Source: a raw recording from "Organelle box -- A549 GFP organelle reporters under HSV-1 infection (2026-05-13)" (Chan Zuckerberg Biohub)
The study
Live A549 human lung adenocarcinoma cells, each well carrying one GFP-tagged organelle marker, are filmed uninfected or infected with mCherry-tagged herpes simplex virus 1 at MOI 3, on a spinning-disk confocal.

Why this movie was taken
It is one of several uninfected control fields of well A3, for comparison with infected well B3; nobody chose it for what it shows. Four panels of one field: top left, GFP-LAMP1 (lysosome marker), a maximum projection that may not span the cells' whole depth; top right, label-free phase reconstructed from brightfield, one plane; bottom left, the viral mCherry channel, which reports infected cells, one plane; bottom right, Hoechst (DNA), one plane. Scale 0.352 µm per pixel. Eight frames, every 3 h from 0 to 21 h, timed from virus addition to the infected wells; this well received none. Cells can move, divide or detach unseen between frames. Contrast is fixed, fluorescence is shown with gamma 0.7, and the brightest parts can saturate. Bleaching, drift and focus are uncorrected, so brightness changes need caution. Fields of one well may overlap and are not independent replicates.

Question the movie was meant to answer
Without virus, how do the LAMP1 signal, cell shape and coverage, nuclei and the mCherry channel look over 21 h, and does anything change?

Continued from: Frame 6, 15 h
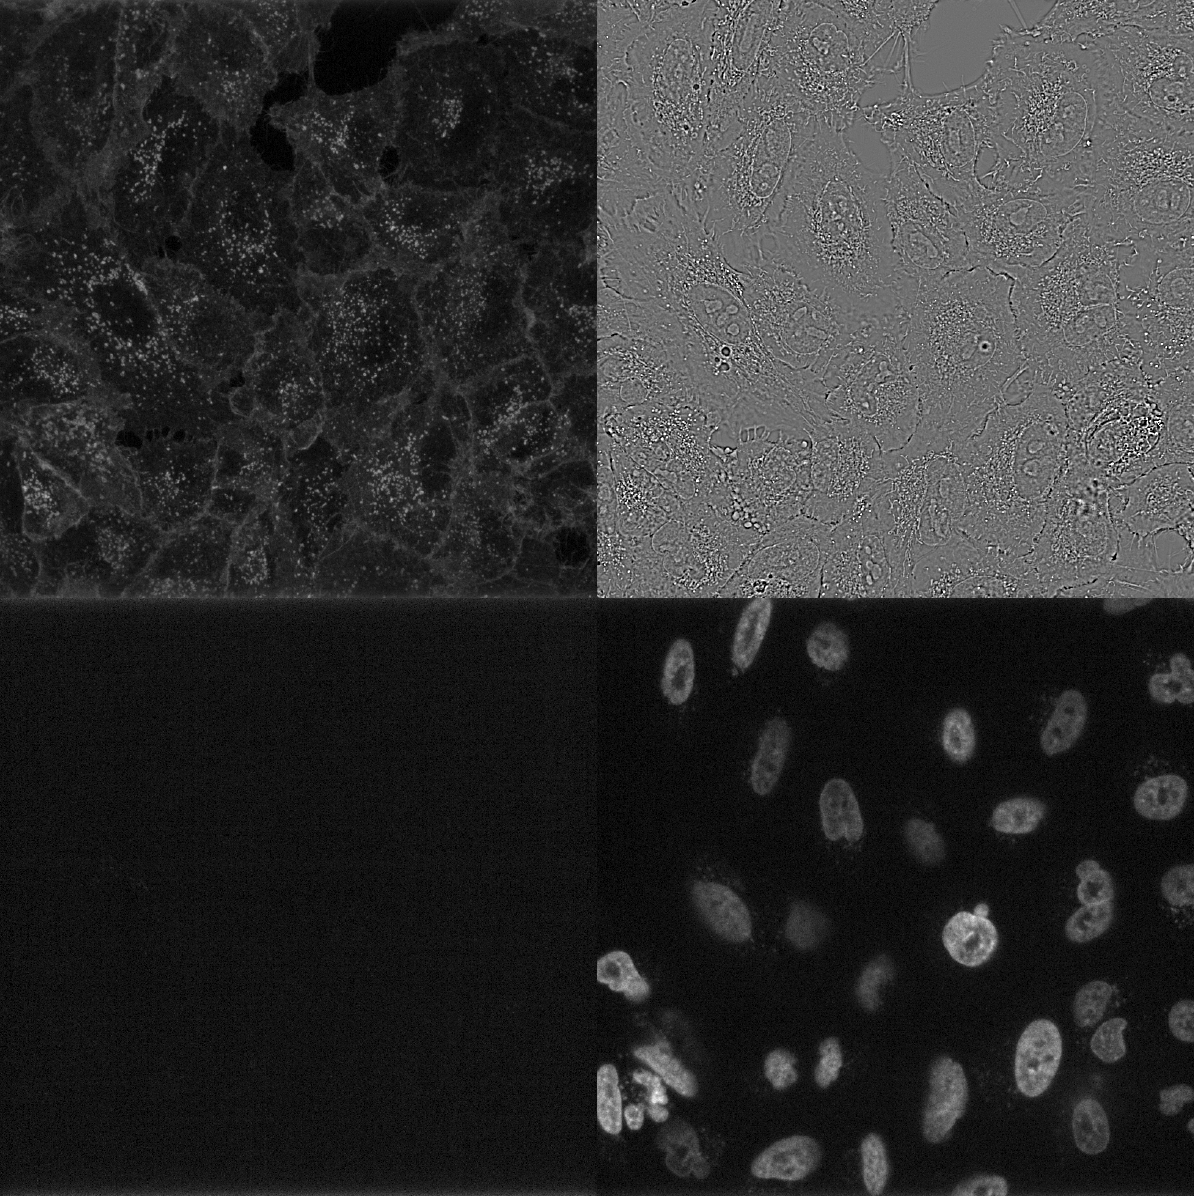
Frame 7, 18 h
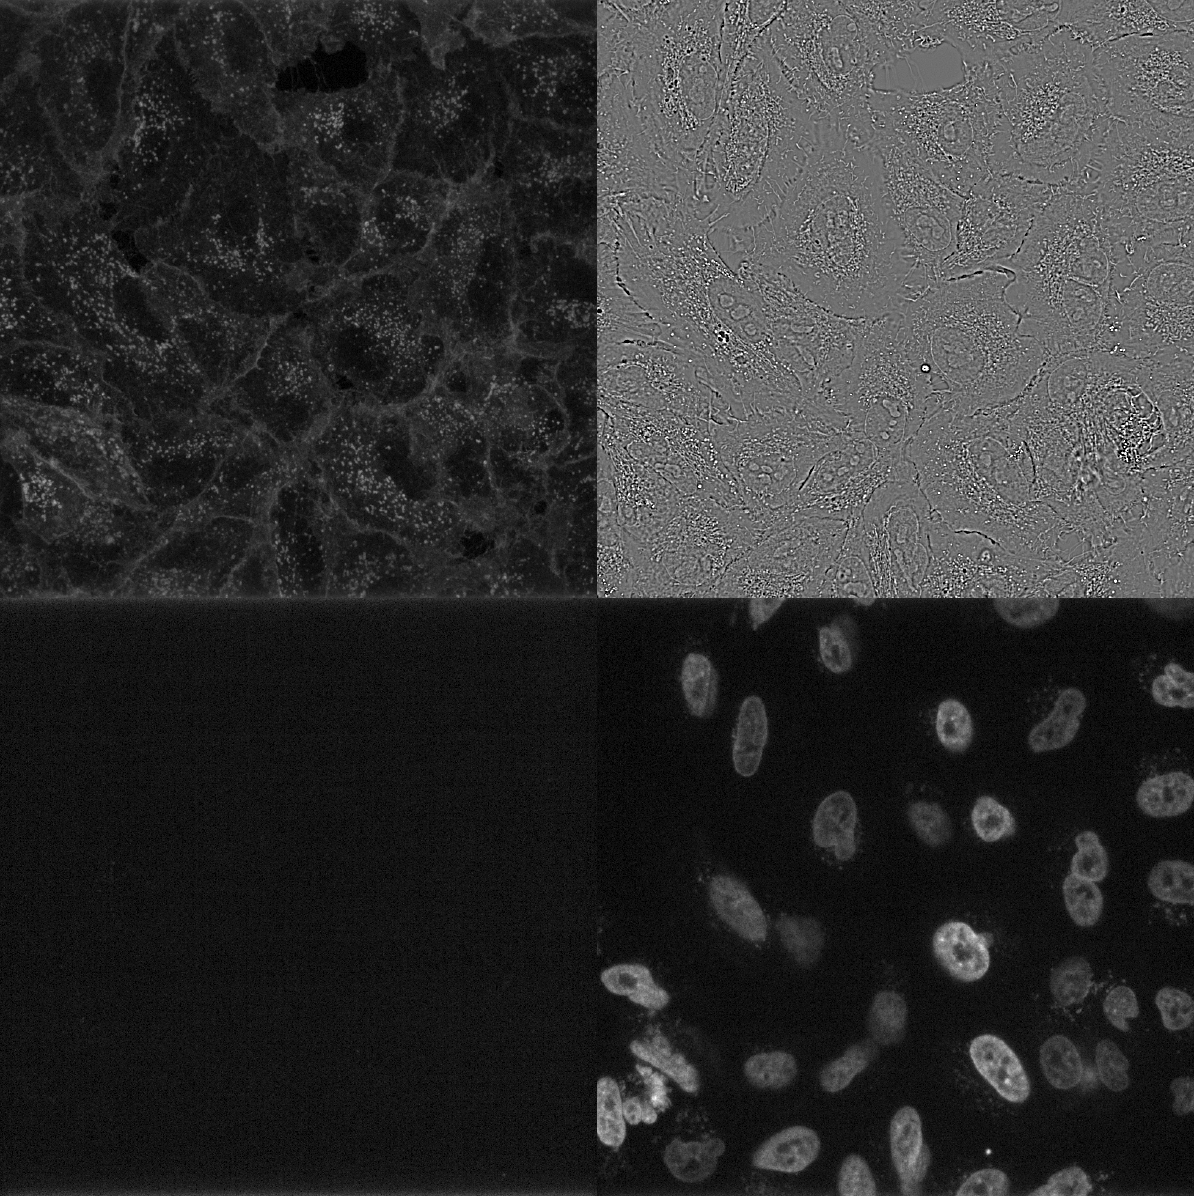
The two divisions are followed by post-mitotic recovery. The small mottled nuclei below the former metaphase cell have grown, smoothed and moved apart, as expected when chromatin decondenses and nuclei expand by import in G1. This supports the unseen division I inferred. Near the metaphase site, one daughter nucleus stays faint, while the other has moved toward this neighbouring pair.

Cells have sealed the strip and shrunk the main gap to a smooth-edged pocket, probably by crawling and edge tension. A new hole beside the broad left-hand cell shows that contacts still shift. LAMP1 outlines borders as wider bands, perhaps because neighbours overlap as they crowd, while lysosomes remain punctate.

At lower right, a smooth pair lies near where one nucleus sat, so division or migration is possible. The central nucleus has become oval, keeping a fainter bud, without condensing for mitosis.

In the lower-left island, the elongated nucleus looks ragged again, so its smoothness at 15 h was probably focus or orientation rather than recovery. mCherry stays dark.

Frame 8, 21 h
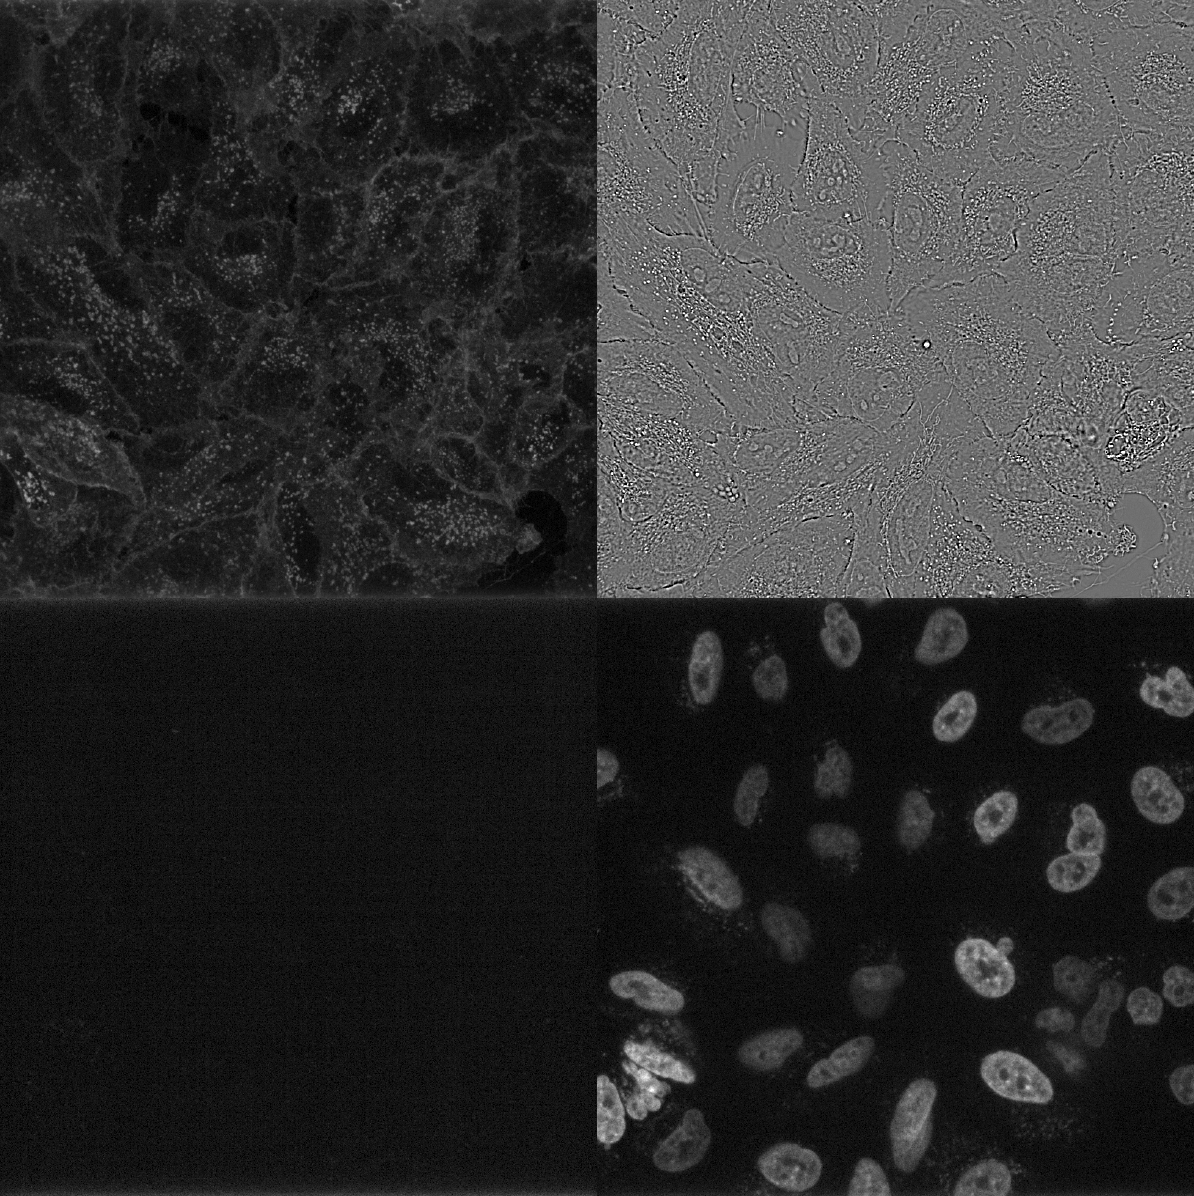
At least two more cells probably divided unseen, so proliferation now fills the sheet alongside migration. The large central cell with the notched nucleus is replaced by two adjoining smaller cells. Nearby, two short nuclei flank the spot where one elongated nucleus lay. All four are small and dim, fitting early G1 nuclei that have split the mother's DNA, though some may sit out of focus. A new opening between the second pair probably remains from rounding and incomplete respreading.

Crawling cells have sealed the main gap. At lower right, however, a small hole has widened beside a blebbed, vesicle-rich margin; retraction seems likelier than death, as no condensed nucleus is visible there.

The central nucleus's bud is now a distinct sphere against its side, strengthening the micronucleus or nuclear-bud reading, and the lower-left fragmented nucleus persists. LAMP1 stays punctate and mCherry dark: without virus, this field shows ongoing division, near-closure and some abnormal nuclei, without widespread rounding or loss.

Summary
A549 epithelial cells crawl, adhere to neighbours and divide, carrying their LAMP1-positive lysosomes with them. At 0 h the cells formed islands. Between 3 and 6 h spreading cells joined these across the lower gap, and bare substrate fell from about 32% of the field at 0 h to 10% at 9 h and 2% by 18–21 h, though small holes kept opening as cells rounded or shifted. Division added cells: one reached metaphase at 12 h, anchored by retraction fibres, and had two daughters by 15 h. A neighbour probably divided unseen in that interval, and at least two more between 18 and 21 h; in each of these three, two nuclei with roughly half the mother's Hoechst signal replaced one. Counted nuclei rose from about 29 to 41, though migration contributes.

LAMP1-positive lysosomes stayed discrete at metaphase and entered both daughters, as expected when cells partition existing organelles. Their clustering loosened as the broad left-hand cell flattened. One small rounded cell with condensed DNA at 0–3 h gave way by 6 h to two adjoining cells with abnormal nuclei, one lobed and one fragmented, probably after a faulty mitosis.

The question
Without virus, LAMP1 remains punctate and mostly perinuclear throughout. Puncta dim steadily from the first interval: the brightest 1% of signal within cells falls by about 56% over 21 h, the diffuse and border signal by only about 17%, so borders become relatively more prominent. Three other fields of this well show a similar fall (49–59%), so it is not peculiar to these cells; bleaching or a culture-wide change could explain it, and this movie cannot separate them. Cells go from islands (0 h) to a nearly continuous sheet (21 h). Most nuclei stay smooth and oval, with mitosis clearest at 12 h and a few persistently abnormal nuclei. mCherry stays at background in every frame, whereas one infected field of well B3, at the same contrast, shows filled cells by 15 h.

The movie answers the question clearly for coverage, division and mCherry, but only partly for LAMP1 amount and individual fates, given 3 h gaps and single-plane Hoechst. Such complete closure is not typical of the well: those three fields still had 8–24% bare area at 21 h. One control field cannot show what infection changes.

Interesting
1. The lower-left rounded cell may have left a prolonged mitosis as two cells with unequal, damaged nuclei; a LAMP1 border lies between them at 6 h and from 12 to 21 h. That argues against slippage into a single cell. I am moderately confident of two cells, less so that both came from the rounded one, since a neighbour could have moved in. Strong illumination can prolong mitosis in other cells [PMC10620154]. Imaging every 5 min with H2B and a membrane marker would test the origin, and fields without Hoechst or with less light would test imaging damage.

2. Two objects at lower right could be confused. A compact, granular cell outlined by LAMP1 is present from early on, and a crescent-shaped nucleus lies beside or within its outline at 15 h. A separate, blurred vacuolated body appears at 9 h and shifts about, probably lying on the sheet. The ringed cell could be partly inside another, but my confidence is low; overlap of compact neighbours would look similar. Membrane-dye z-stacks and ROCK inhibition, since entosis depends on ROCK in other carcinoma cells [PMC10787830], would help.

3. Hoechst specks outside nuclei more than double in density, from about 16 to 38 per 10,000 µm² of cell area, and also rise in three other control fields. They coincide with LAMP1 puncta far more than chance allows, which favours dye or autofluorescent material accumulating in lysosomes over mitochondrial DNA or mycoplasma. GFP bleed-through is unlikely, because specks rise while LAMP1 dims. I am fairly confident of the location, unsure of the content; unstained wells and bafilomycin would separate dye from autofluorescence.

